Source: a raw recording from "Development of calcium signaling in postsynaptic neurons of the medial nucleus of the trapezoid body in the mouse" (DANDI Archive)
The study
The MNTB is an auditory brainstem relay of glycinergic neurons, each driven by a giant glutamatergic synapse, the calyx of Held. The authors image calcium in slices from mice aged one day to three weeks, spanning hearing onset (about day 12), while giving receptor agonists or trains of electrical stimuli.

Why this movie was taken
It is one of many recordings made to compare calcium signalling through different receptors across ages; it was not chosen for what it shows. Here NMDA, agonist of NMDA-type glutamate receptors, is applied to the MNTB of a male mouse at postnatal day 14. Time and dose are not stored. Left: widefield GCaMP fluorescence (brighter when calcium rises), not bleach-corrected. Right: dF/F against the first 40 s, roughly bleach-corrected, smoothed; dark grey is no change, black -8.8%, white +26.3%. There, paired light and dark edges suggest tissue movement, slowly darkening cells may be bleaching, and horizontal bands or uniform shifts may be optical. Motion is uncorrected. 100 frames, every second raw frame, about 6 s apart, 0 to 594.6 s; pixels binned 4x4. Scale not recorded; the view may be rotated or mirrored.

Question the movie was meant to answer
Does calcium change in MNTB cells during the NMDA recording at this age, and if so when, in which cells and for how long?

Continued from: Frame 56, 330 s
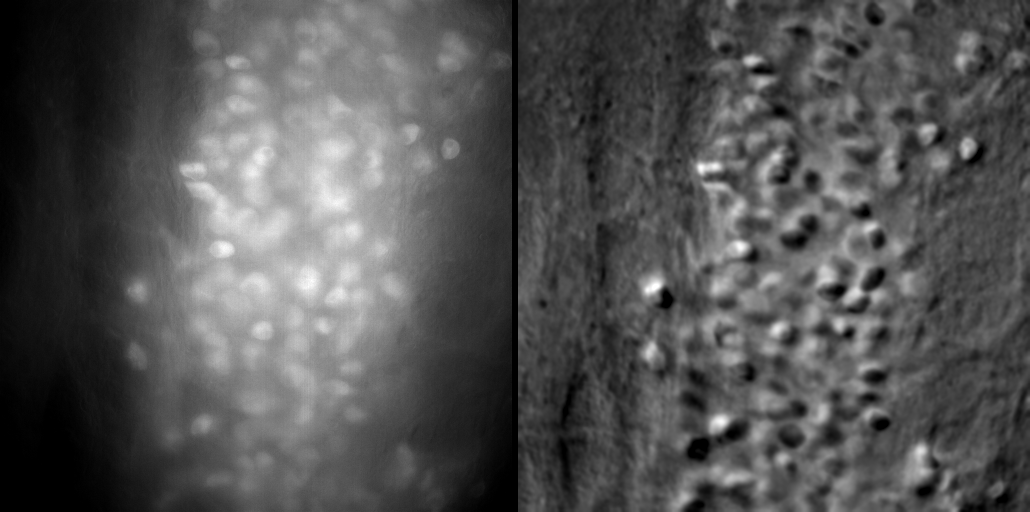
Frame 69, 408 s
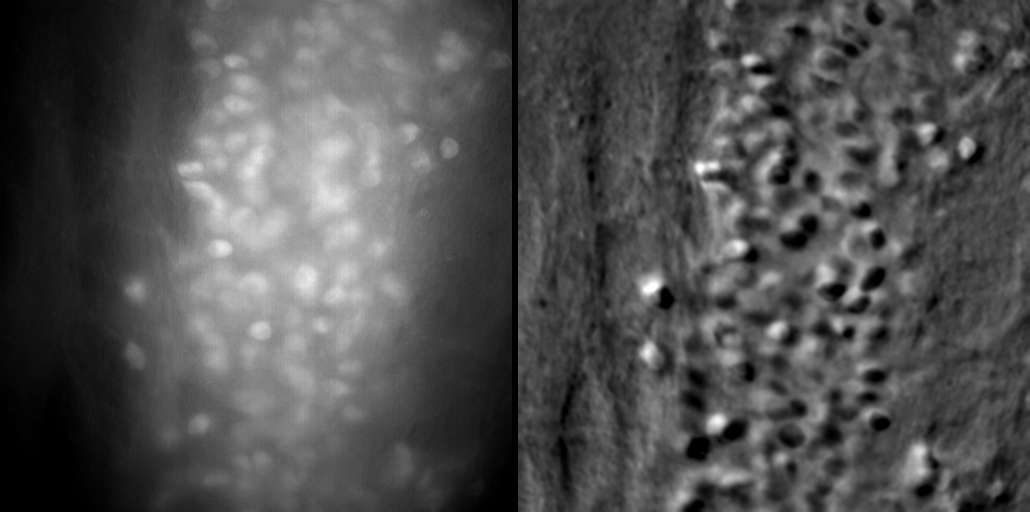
The principal neurons are clearing their calcium. Over these 78 s the centre of the column falls from about 6.4 to 4.3% above baseline, roughly half of its peak, with no new cell rising against the trend. The fall is smooth and shared by somata and the tissue between them, as expected if NMDA is washing out of the slice and pumps, exchangers and stores are removing calcium faster than it enters. Receptor desensitisation could contribute, but would not need to act so slowly.

Some of the dimming in the GCaMP image is bleaching, and the bleaching correction is rough, so the pace of recovery is only approximate. Before its calcium rise, though, the column centre faded much more slowly than it does now, so bleaching at that rate does not account for the whole fall. Meanwhile the slice keeps creeping: somata in the column and isolated ones on both flanks slide the same way, several of the sharpest blur, and their dark sides deepen. Recovery can therefore be followed for the nucleus as a whole, but no longer reliably cell by cell.

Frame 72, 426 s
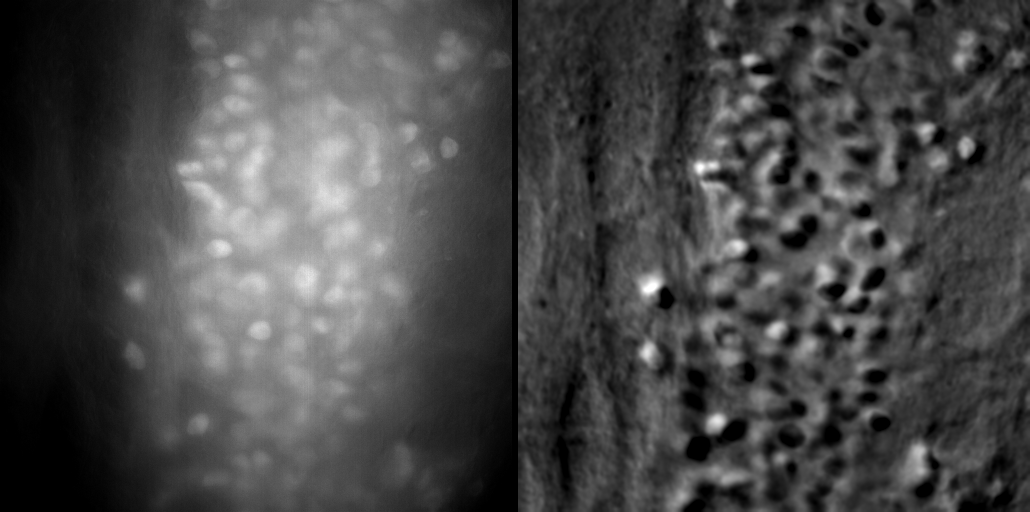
The principal neurons continue to lose calcium slowly: the centre of the column slips from about 4.3 to 3.3% above baseline between 408 and 426 s. Much of the visible darkening at 420 s is something else. Both ends of the column and the sparsely labelled flanks darken in that one sample, by as much as or more than the column centre, after a slight shared lightening at 414 s. Calcium clearance would be gradual and confined to labelled cells and their dendrites, so most of this step is probably optical.

Underneath it the recovery goes on, as expected for agonist leaving the tissue and pumps catching up. The nucleus has still not returned to its resting level more than four minutes after the first cells responded. The paired edges keep their shape over these 18 s because the creep is too slow to see in so short a stretch.

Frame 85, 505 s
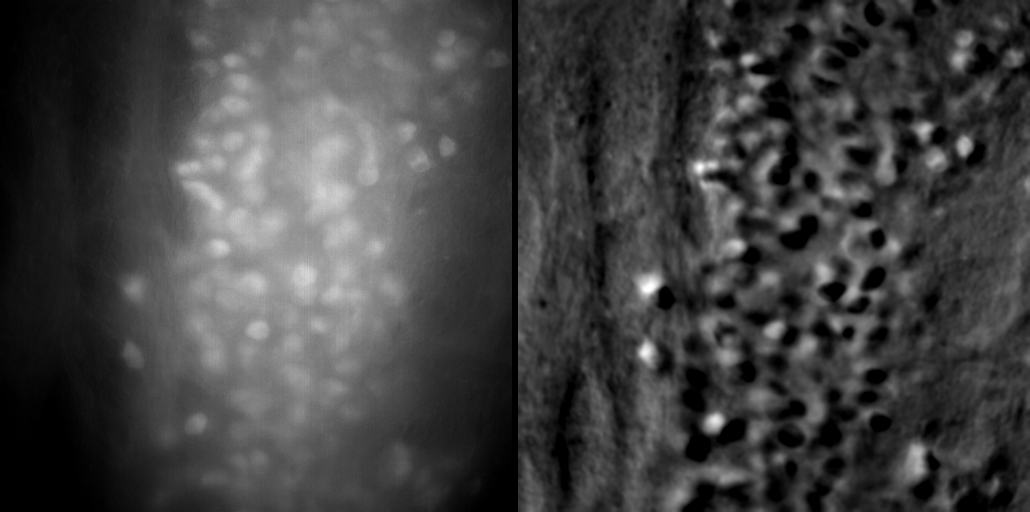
The principal neurons complete most of their recovery in this stretch. The centre of the column falls from about 3% to about 1% above baseline by 505 s, so the tissue-wide calcium signal is nearly gone, some five and a half minutes after the first cells rose. Since the rough bleaching correction is tied to the end of the recording, the return to zero is partly built in; even so, the uncorrected fluorescence shows the same steady fall, and no soma rises against it.

The slice is still creeping, and the dark patches in the column widen gradually as bright cells leave their baseline positions and focus. Some outlines sharpen instead: a soma on the flank shows a clearer rim around a darker centre, and an elongated profile nearby looks crisper. A shifting focal plane explains this better than calcium entry, which should brighten the cytoplasm without sharpening it. The strong dark patches therefore mark displacement, while the fading of the shared glow marks calcium clearance together with bleaching.

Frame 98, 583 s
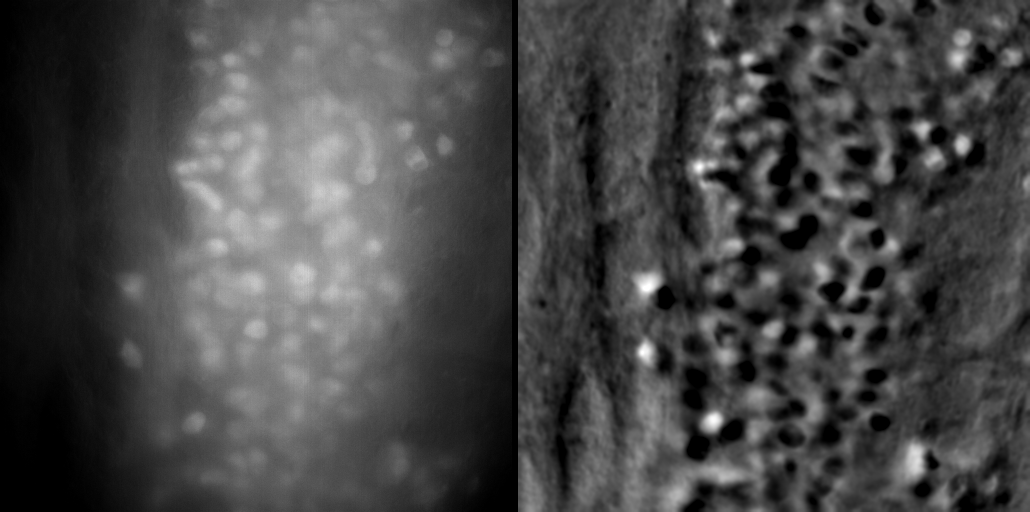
The principal neurons have settled back to a low, nearly steady calcium level from 505 to 583 s. The centre of the column stays within about 1% of baseline, and the uncorrected fluorescence, which had been falling for minutes, flattens to a slow decline of about 1%. That flattening supports real recovery, because bleaching alone would not be expected to pause just as the response ended. The cells neither rise again nor show the lasting overload expected if many had failed to handle the calcium, although later injury would not show here.

Somata in the column and on both flanks continue to shift the same way. Isolated flank somata show this best: each light body sits beside a dark patch where the cell probably lay during baseline, so its strong signal now marks displacement rather than calcium. These late edges do not undo the earlier response, which appeared as even filling of cells followed with the movement.

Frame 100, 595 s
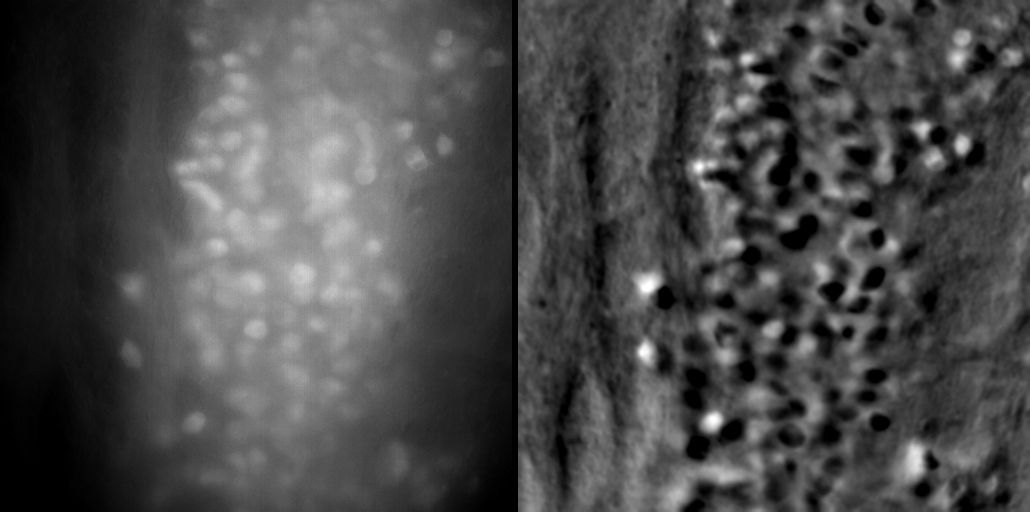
The principal neurons end the recording with calcium back near its resting level. From 583 to 595 s no soma brightens or fades on its own, and positions almost hold. The slight lightening in these last samples, about half a percent, covers the dim tissue beside the column as well as the cells, so it is probably optical.

Across the ten minutes, then, the MNTB gave one slow calcium response: first a cell at the margin at 162 s, then scattered somata from 168 s, then the whole column, with a peak near 250 s and recovery to near baseline by about 500 s. The triangular cell at the margin now lies beside a dark streak because it has moved, but its step came within a sample or two, long before the displacement grew this large. NMDA reaching the tissue is the likely cause, with magnesium block at P14 evidently incomplete. The application time is not stored and no receptor blocker was tested here, so the receptor and the route of calcium entry remain inferred.

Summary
MNTB principal neurons normally fire when glutamate from a calyx of Held opens AMPA receptors; NMDA receptors can add calcium where magnesium block is incomplete. Here the GCaMP-labelled neurons stayed quiet for over two and a half minutes, apart from slice creep and broad optical steps shared with the dim flanks. At 162 s a triangular cell at the column margin stepped up in calcium, and from 168 s scattered somata filled one after another. By 204 s the whole column, somata and the tissue between them, was brighter; the centre of the column peaked about 8% above baseline at 246 to 258 s. It then recovered slowly, to about half by 400 s and to about 1% by 505 s, while the flanks changed much less or, on one side, rose early and briefly. Creep moved the cells by more than half a soma width over the recording and took many out of focus, so strong late light and dark edges show displacement, not calcium.

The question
Yes: calcium rises once, slowly, across most of the MNTB. Onset is about 162 s, peak about 250 s, and the rise lasts roughly four to five and a half minutes, depending on the bleaching correction, which partly fixes the return to zero. Followed with the movement, 107 of 123 somata were more than 2% brighter at 240 to 264 s than just before the rise; in widefield images some of that light comes from neighbours and from other depths. The mean over the column centre rises while the creep, already running for minutes, produces no such gain beforehand, which argues against movement or focus. Another NMDA recording from this mouse also rises from about 170 s, and P14 slices from two other mice from about 160 to 200 s, which supports an agonist response. AMPA in the same mouse gave a smaller, shorter rise from about 140 s. Application time, dose and a receptor blocker are missing, so NMDA as the cause is likely, not proven.

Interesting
1. Cells did not respond together. The triangular marginal cell led, an isolated soma outside the column and a corner cluster followed, and the mid-column lagged by up to half a minute. Drug access, receptor number or cell type could explain this; the order is clear, its cause a guess. Local NMDA puffs with staining for neuronal, glial and glycinergic markers would test it.

2. The dim tissue on one flank rose by 3 to 4% at 162 to 168 s, then faded while the column was still climbing. Neuropil, glia or out-of-focus cells could respond first, or it may be optical; confidence is low. Confocal imaging with NMDA plus its blocker AP5, and a vehicle control, would separate these.

3. The tissue creeps throughout and moves somewhat faster during the rise, about 2 pixels per minute against 1.3 before. Since creep began long before the response, mechanical settling is likeliest; swelling promoted by NMDA could add to it, with low confidence. Volume imaging with beads fixed to the chamber, comparing vehicle, NMDA and NMDA plus AP5, would distinguish them.

